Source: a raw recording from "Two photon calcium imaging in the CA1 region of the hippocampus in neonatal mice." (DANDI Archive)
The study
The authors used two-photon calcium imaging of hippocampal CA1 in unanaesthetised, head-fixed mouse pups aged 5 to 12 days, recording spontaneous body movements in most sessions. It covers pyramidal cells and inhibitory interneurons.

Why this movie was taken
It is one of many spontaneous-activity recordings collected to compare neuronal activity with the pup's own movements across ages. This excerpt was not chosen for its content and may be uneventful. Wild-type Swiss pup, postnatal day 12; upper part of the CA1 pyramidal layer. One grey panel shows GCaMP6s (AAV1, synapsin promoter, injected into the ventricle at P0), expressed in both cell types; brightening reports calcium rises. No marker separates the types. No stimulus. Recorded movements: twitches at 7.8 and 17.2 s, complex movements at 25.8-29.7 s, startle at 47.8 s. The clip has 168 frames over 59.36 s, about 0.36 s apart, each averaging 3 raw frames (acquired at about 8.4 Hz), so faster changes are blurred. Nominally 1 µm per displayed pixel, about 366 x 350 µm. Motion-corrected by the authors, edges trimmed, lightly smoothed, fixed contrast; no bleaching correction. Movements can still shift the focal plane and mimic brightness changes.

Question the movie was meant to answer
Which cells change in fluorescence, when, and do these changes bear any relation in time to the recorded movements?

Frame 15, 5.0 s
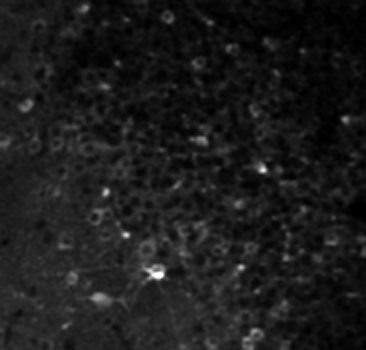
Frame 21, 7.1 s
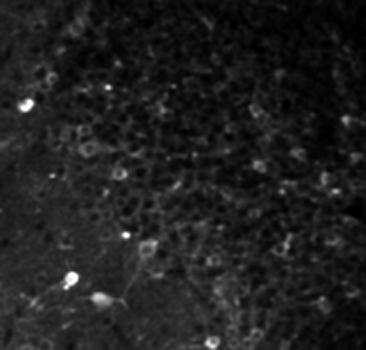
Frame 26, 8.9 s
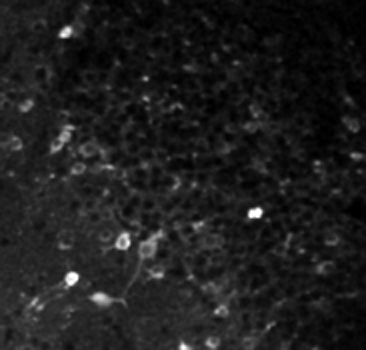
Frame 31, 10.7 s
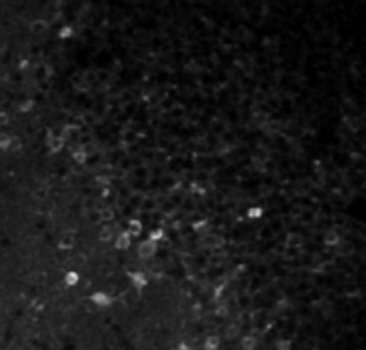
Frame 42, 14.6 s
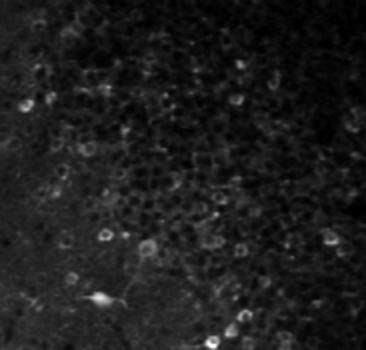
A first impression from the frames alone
A multipolar neuron recurs in the quiet periods, about 1.5-3 s after movements. Seen: a branched soma appears at the same place (within about 2 µm on the sheets) at 1.1-1.4 s, 9.2-10.7 s, 20.3 s (weakly) and 49.1-50.8 s (diffusely). Three of these follow the two twitches and the startle by roughly 1.3-3 s. The first falls in the only other comparable quiet period (0-3 s). It is not evident in the 30-33 s lull. Its neighbour 20 µm away fires mainly outside the lulls (5.0, 35.5-37.0 s, modestly near 54 s). The notes described these events singly and did not connect them to the lulls. Inference: this may be a local interneuron recruited late, which helps to impose or maintain the quiet. It could equally be an ordinary cell released by the quiet, or one that only becomes easier to see as the background dims or the plane shifts. Four events and one missed lull make this a lead only.

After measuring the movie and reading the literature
A branched neuron fires as the population quiets
In one minute of recording from a 12-day-old mouse pup's hippocampus, one branched neuron lit up about 1.4-2.7 seconds after 3 of 4 recorded movements, while activity around it was falling, but so few events in one chosen cell could be chance and cannot show whether it quiets its neighbours.

Two things must come first. The corrected test of this cell's timing does not reach significance (p 0.08-0.17, or 0.28-0.48 if a doubtful fifth event is counted), and 0 of 5 other movies repeat its link to movement. The decisive tests, the whole session and a cell-type marker, cannot be run here.

What is seen is sound. One branched neuron brightens four times in a minute, first at 1.07, 9.24, 19.91 and 50.12 s, with dF/F of 0.70, 0.98, 0.40 and 0.44 after local background subtraction. Three of the four share a footprint (0.94-0.98) that its 20 µm neighbour's bursts do not (-0.33, -0.16). The fourth, after the startle, is in the same place within about 2 µm but rounder, so a shifted plane or a second cell is possible; its rise is not a focus step.

Three of four recorded movements are followed by a transient, 1.4-2.7 s after onset. The complex movement has only a faint bump. All four transients lie on the falling limb of population activity, more steeply than at about 98-99% of shifted times, and 0 of 139 other cells is more extreme. Yet among that many cells shifted at random an equally extreme one arises in 8-17% of runs, so chance keeps about a third of the probability. Four seeds are more negatively correlated with the population overall, and no movie holds more falling-phase cells than shuffling gives.

Whether the cell precedes or follows the fall is unresolved. After the first twitch both happen within one or two frames. After the second twitch and the startle its main rise trails the fall by about 1 s, but small shoulders come at or before it. It may contribute to the quiet, respond to the same input, or merely coincide. None of these was tested, and calling it an interneuron rests on shape.

Could the processing have made this? Averaging 3 raw frames limits timing to about 0.36 s and blurs the order, but cannot create 2-3 s transients. A single plane leaves depth overlap open for the fourth event. The excerpt matters most: it is 504 of 12,500 raw frames, about 4% of the session, and the cell was picked after viewing it.

The nearest opened paper, the source PMC9363116, reports that interneurons as a group stay active after movement at P10-12 while pyramidal cells fall. What is left is one cell's delay, a lead to test by averaging the full session on every movement.

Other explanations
Roughly exclusive shares, with the best explanation at 55% (about 12 of those points for a cell that also helps to impose or maintain quiet).
1. Sparse cell that landed there by chance: 35%. For: corrected p 0.08-0.48; no excess of such cells in 6 of 6 movies; whole-trace correlation with the population only r -0.38, circular p 0.065, with 4 of 279 seeds more negative. Against: own shift tests.
2. Ordinary cell released by quiet: 6%. For: other onsets are few while it fires. Against: it fires early in the fall, and is silent or nearly so through the long 31-35 s lull.
3. Visibility, focus or bleed-through: 4% for the first three events. Against: rises of 12-45 noise SD, decay over 2-3 s, same footprint, background subtracted, no field-wide step. The neighbour also rose at 8.5 s, but the 9.9 s footprint does not include it. For the 50 s event alone, a different cell stacked in depth is about 20% likely.
4. Interneuron imposing or maintaining the quiet: untested; timing neither supports nor excludes it, and no perturbation or marker exists here.

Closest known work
Nearest, opened: PMC9363116. Same dataset and age, and interneurons active after movement while pyramidal cells are quiet. Left as new: one cell's 1.4-2.7 s delay onto the falling limb, in 3 of 4 movements, without a corrected significance.
PMC11501041, opened (passages): adult CA1, single-interneuron photoactivation with positive and negative effects and more synchrony in immobility; causal and adult, no post-movement lag.
PMC6428725, opened (passages): adult oriens/alveus interneurons in locomotion and immobility; state averages, no lag after movement.
PMC10808551, PMC6850773, PMC11844635: not opened, search abstracts only; interneuron types in adults.
Searches in checks returned nothing recognisably the same in pups. Adult reports of cells active when running stops are recalled only, not checked.

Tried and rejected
- Focus or drift for the first three events: rejected. Bleed-through from the neighbour: rejected.
- 'It cannot start the lull': withdrawn after the frame-by-frame count.
- Fifth event at 30.8 s completing the set: not relied on; including it raises the corrected p to 0.28-0.48.
- Most extreme cell as proof: rejected, corrected p 0.08-0.19 for 3 or 4 events.
- Onset rate at its onsets: p 0.055 at lag 0, 0.027 at +0.5 s, 0.009 at +1 s, 0.13 at -0.5 s, 0.64 at -1 s; seven lags, uncorrected.
- Automatic detection at the nearest seed (6.4 px off) found 3 onsets and missed the 50 s event, so by the automatic score it hit 2 of 3 brief movements, as did 3 of 279 seeds in all.
- Replication: 0 of 5 for the movement link, 1 of 5 for the falling phase.

